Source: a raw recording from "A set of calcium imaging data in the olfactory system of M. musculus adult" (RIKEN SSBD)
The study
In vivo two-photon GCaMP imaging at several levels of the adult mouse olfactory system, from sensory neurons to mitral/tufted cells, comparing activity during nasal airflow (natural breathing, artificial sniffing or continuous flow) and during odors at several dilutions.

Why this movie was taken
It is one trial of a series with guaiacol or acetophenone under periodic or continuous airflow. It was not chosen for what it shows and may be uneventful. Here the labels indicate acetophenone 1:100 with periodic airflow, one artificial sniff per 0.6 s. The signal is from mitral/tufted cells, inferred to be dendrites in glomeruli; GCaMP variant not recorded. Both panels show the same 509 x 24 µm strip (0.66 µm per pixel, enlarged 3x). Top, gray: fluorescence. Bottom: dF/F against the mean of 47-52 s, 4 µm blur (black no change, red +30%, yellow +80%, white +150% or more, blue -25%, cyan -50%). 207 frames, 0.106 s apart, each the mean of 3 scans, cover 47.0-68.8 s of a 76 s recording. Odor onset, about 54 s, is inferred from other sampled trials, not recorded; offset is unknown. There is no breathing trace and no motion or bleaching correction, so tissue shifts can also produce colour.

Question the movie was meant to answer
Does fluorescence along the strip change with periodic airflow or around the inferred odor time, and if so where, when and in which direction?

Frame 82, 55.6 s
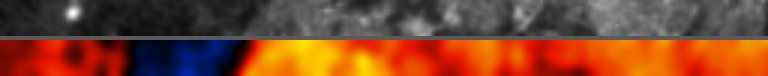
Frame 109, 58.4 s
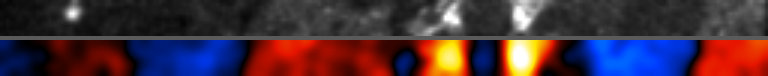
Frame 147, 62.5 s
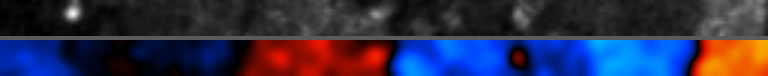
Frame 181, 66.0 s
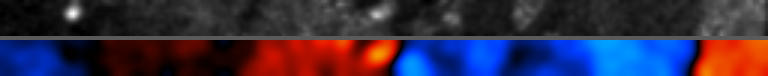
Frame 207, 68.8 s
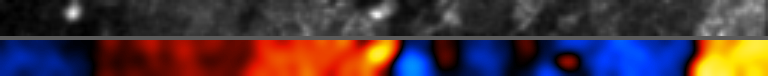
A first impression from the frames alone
After odor pulses stop, one glomerular domain restarts with larger airflow-paced pulses at a new sniff phase. Seen: odor pulses end near 60.1 s and the domain drops below baseline near 60.4-60.8 s. From about 61 s it pulses again once per sniff, grows over several sniffs to about +140% (odor pulses reached about +90-120%), then slowly shrinks but is still strong at 68.8 s. The kymograph shows the gap, the growth and the decline. The notes place the new peaks about 0.4 s later (or 0.2 s earlier) in the sniff than the odor peaks, while the patch keeps its timing. They also report that the effect repeats in a second trial and is absent under continuous airflow. Pre-odor airflow swings were only about 10%, so this is not a return to the earlier rhythm. Inference: odor retained in the nose may be released at another point in the airflow cycle, the sensory neurons may be sensitised to airflow, or the dendrites may rebound or be disinhibited. A response to moving air that is larger than the odor response and depends on recent odor is not explained by the background.

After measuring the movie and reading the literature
Air alone drives stronger pulses after an odor
In one imaged strip of a mouse olfactory bulb, in both trials with pulsed air, two patches of output-neuron dendrites kept pulsing once per artificial sniff for about 8 seconds after the odor pulses apparently ended, at an earlier point in the sniff and in one patch about 1.5 times more strongly than late in the odor, whereas both trials with steady air showed no such pulses.

What could not be tested comes first: there is no valve, pressure or odor trace and no pulsed-air trial without odor, so neither true odor offset nor the cause can be established. All evidence is six trials of one strip, apparently one animal.

The strip crosses several glomerular domains, each weakly modulated once per 0.6 s sniff before odor. Acetophenone produces ten pulses. Domain C near the middle and F at the end follow them throughout; others respond strongly at first and fall below baseline.

The after-effect is real in 2 of 2 pulsed-air acetophenone trials. In trial 99, F dips after 60.0 s, restarts at 60.97 s and is still strong at 68 s. Amplitude just after odor is 1.34, against 0.93 late in odor and 0.12 before; trial 100 gives 1.38, 0.89 and 0.11. Of 25 post-odor cycles measured, 19 exceed the largest odor swing in F, but only 6 in C. All 25 F peaks fall 0.22 s or so earlier in the sniff than odor peaks. The rate is unchanged and non-activated domain B holds its phase within about 0.06 s. Averaging and gamma do not produce this.

The first reader saw one domain; C also restarts and E returns weakly at the end. F and C had different pre-odor phases (0.18 and 0.38 s relative to B) and now peak within 0.1 s of each other.

In 2 of 2 continuous-air trials the same domains follow odor pulses but show no rhythm afterwards (0.01 or less) and are suppressed. In 2 of 2 guaiacol trials F gives a weaker, shorter after-response nearer its old phase. Guaiacol was ten times more dilute, so odor and concentration cannot be separated.

My preferred explanation, inferred at about 50%, is odor retained in the nose, cleared by each puff and returning in each pause or reversed stroke. Against it: no tonic activity under steady air, no restart in A, and growth of B, which acetophenone did not excite. A history-dependent change in sensory neurons or circuit (25%) and leaking or late odor (20%) remain open.

The nearest paper opened, Short & Wachowiak 2019, reports small post-odor transients put down to incomplete clearance and suggests that clean-air inhalation can remove intranasal odor drive. New, as far as read, are the duration, size in F, shifted phase and absence under steady air. The parent paper was not readable and may plot these traces. Decisive tests are a photoionisation trace in the nose, sensory-axon imaging, and switching airflow mode right after odor.

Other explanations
1. Odor history changes the circuit or sensory neurons, so plain airflow drives these domains more strongly and at a new phase (rebound, disinhibition, mechanosensory sensitisation). About 25%. For: pre-odor air drive exists, amplitude rises about 11-fold in F, C's swing builds over several sniffs, B grows too. Against: a pure gain increase should keep each domain's air phase, and F and C leave theirs; guaiacol-driven A and E do not restart. Re-timed inhibition would still fit.

2. Late, mistimed or leaking odor delivery. About 20%. For: no stimulus log; ten odor peaks in every pulsed and continuous trial suggest counted delivery, and the line could leak on the opposite stroke. Against: absent in both continuous trials, which also got ten pulses; A and E show no second large response, though both could be adapted.

3. Ordinary after-discharge of mitral/tufted cells with breathing modulation. About 4% alone. Against: absent under continuous flow; a clear trough comes first.

4. Motion, focus, scatter, averaging or display. Below 1%.

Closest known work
Nearest: PMC6597857 (opened; Short & Wachowiak 2019), mitral/tufted GCaMP under artificial inhalation. Same: small transients right after odor, put down to incomplete clearance; suggests clean-air inhalation can remove endogenous odor drive. Left as new, as far as read: after-pulses that repeat for about 8 s, exceed the odor pulses in one domain, sit at a new sniff phase, and are absent under steady air.

PMC6397952 (opened): mitral/tufted cells that respond to odor decrements. Differs: compares concentration between sniffs; no pulsed-versus-steady air comparison in the passages read.

PMC3578271 (opened): juxtaglomerular OFF cells with a transient at odor offset. Differs: transient, no repeated pulses in the passages read.

PMC7378796 (opened): sniff-locking and odor-evoked phase advance in mitral cells; says Iwata 2017 found a phase advance with airflow frequency. Differs: shift during odor.

PMC4672005 (opened): concentration and adaptation effects on mitral/tufted latency during odor sniffs.

PMC13116878 (opened): airflow-driven glomerular activity, summarising Iwata 2017. No post-odor airflow effect in the passages read.

PMC3626767, PMC4208450, PMC3027679, PMC4585128 (opened): the words searched gave nothing on post-odor pulses.

Patterson et al. 2013 'odor afterimage' (PMC3761593; tried, not available): a lead from memory only.

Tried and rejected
Changed pump rate: rejected, about 1.66-1.68 Hz throughout, and B stays within about 0.06 s after odor. Motion, saturation, duplicated frames: rejected. Scatter from one domain: rejected, two sharp-edged domains with little modulation between them and a 0.06-0.08 s lag. Fixed-time event: rejected, odor end and restart both move by 0.42 s between trials 99 and 100, gap 0.95 s in both. Return to the pre-odor rhythm: rejected by amplitude and phase.

Processing: averaging three scans cannot create the phase change; a synthetic 0.6 s pulse train sampled the same way gives phases constant to 0.003 s across windows and recovers a shift of about 0.39 s for an imposed 0.37 s. Gamma changes the size ratio, not phase or direction. The baseline choice (47-52 s) is a constant divisor within a region and cannot alter ratios or phase. The excerpt ends at 68.8 s, so the end of the effect is not seen; the narrow strip cannot show how many glomeruli do this.

Not supported: that any strong odor response causes it (guaiacol-driven A and E do not restart), with the concentration confound noted. My own earlier wording that C's pulses were always at least odor-sized, and that F's swing builds over four sniffs, was dropped after a check and rechecking a check.

